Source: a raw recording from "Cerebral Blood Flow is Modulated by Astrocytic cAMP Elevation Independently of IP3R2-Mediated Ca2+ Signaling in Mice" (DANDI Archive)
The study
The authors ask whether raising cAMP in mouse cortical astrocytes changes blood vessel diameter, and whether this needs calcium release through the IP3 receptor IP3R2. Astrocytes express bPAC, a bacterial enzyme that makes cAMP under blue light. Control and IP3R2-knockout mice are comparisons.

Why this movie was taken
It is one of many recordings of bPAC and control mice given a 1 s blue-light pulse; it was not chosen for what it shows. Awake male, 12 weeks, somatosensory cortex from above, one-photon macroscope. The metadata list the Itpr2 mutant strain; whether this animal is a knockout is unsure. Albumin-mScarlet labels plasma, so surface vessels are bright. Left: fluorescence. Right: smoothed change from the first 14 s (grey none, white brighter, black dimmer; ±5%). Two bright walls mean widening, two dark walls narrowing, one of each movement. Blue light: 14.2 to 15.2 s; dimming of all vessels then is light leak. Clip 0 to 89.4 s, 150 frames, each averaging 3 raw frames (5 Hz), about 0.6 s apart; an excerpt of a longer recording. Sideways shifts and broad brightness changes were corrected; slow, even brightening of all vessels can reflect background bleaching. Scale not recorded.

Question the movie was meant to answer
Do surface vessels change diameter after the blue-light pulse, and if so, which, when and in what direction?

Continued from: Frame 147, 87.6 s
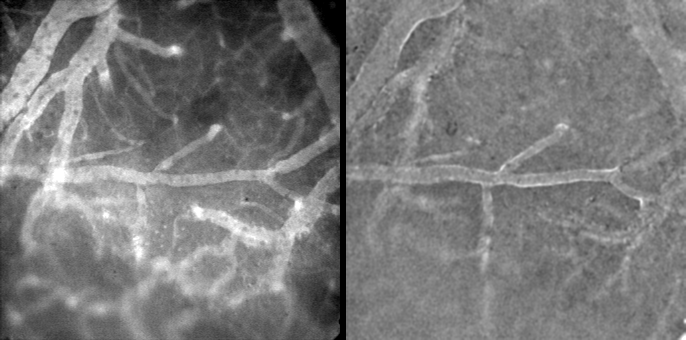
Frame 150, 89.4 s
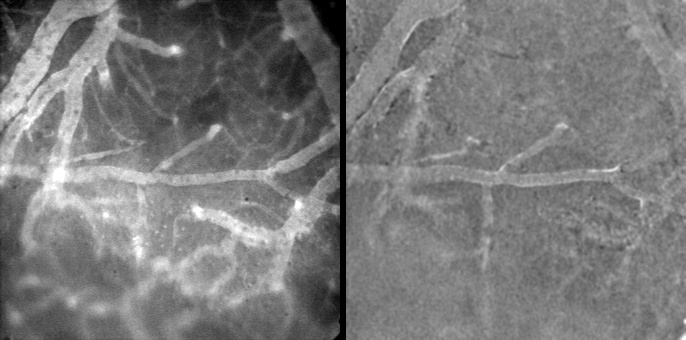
The probable arteriole ends the clip about 9% wide, less than half its peak, about 75 s after light onset. Both walls are sharp at 87.6 and 88.2 s, then soften by 88.8 s and stay softer at 89.4 s. The oblique branch's edges weaken too, and the opposite branch's far stretch dims. Over the last 12 s the lumen averages only about 6% wider than at rest, against 15 to 17% from 21 to 36 and 53 to 68 s, so muscle is probably regaining tone.

Over the clip, widening became persistent only after the pulse and stayed selective for this connected tree and the largest trunk, with brief returns to baseline, as at 50.4, 69.0 and 82.8 s. Lingering astrocytic cAMP driving dilator release is a plausible cause. Two control mice in this dataset show no comparable lasting dilation, which makes a flash effect alone less likely, but spontaneous arousal can't be excluded from one recording. Because the genotype is uncertain, this recording can't show whether IP3R2 is needed.

The largest trunk, probably an artery, ends about 4% wide. The branching trunks, probably venules, show no comparable dilation; a bright single wall on one of them fits a small displacement or slight distension.

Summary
Arteriolar smooth muscle sets how much blood enters the cortex, while venules have little contractile muscle and mostly follow passively. In this awake mouse, the crossing vessel, probably an arteriole, wavered by about 5% either way before the light. It widened fleetingly at 15.0 s and by about 8% at 18.0 s. A stronger dilation built from 20.4 s to about 20% by 27 s, recurred to about 22% at 45 to 49 s, held near 20% at 55 to 60 s, and then waned to an average of 6% over the last 12 s. Its oblique and opposite branches followed, so muscle probably relaxed along the whole tree. Brief narrowings, as at 31.8, 37.2, 39.6, 50.4, 69.0 and 80.4 to 82.8 s, took it to or near resting calibre and usually reversed within a second or two. They involve only the arterial tree while fine vessels stay sharp, so they are real lumen changes, not focus shifts. The largest trunk widened by up to 8% and moved in step, so it is probably an artery; the branching trunks, probably venules, showed no comparable dilation. cAMP, made by bPAC in astrocytes, could cause release of a dilator, but neither astrocytes nor cAMP is visible here.

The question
Partly answered. The probable arteriole, its branches and the largest trunk dilate after the pulse: paired bright walls appear at 17.4 to 18.0 s, are strong and continuous by 21.0 to 21.6 s (about 13% for the arteriole, 8% for the trunk), peak at 22% around 45 to 49 s and are weak but present at 89.4 s. No frame before the light shows widening beyond about 5%. No vessel shows sustained constriction. Cause is only partly addressed. Two control mice in the dataset show no lasting dilation, though one widens briefly by 3 to 5% just after the flash, so the earliest episodes need not involve cAMP. Blue light alone can dilate pial arterioles in mice without opsins (PMC5290324), and running dilates them within about 0.6 s (PMC7556878). The uncertain genotype leaves IP3R2 untested.

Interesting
1. The arterial tree repeatedly narrows and reopens within one to two seconds, at small amplitude before light and larger when dilated. Brief constrictor bursts or pressure changes with movement or breathing, acting on relaxed arteries, could do this. Sure that calibre changes, unsure why. Test: faster imaging with breathing, blood pressure, pupil and locomotion recorded.

2. The thin vessel's looped continuation darkens at 83.4 to 84.0 s, stays dark about three seconds and mostly refills by 87.0 s, beside a bright stretch; the loop also darkens near 25 and at 69 s. A recurrent, transient red-cell plug is probable; local narrowing is possible. Moderately unsure. Test: fast line scans with labelled red cells, comparing stall frequency with and without light.

3. The ring-like vessels and adjoining probable vein tend to brighten when the arterial tree narrows, as at 50.4 and 69.0 s, but not always. Arterial and venous volume may trade places, with plasma content varying too. Low confidence. Test: simultaneous haematocrit, velocity and venous diameter imaging.

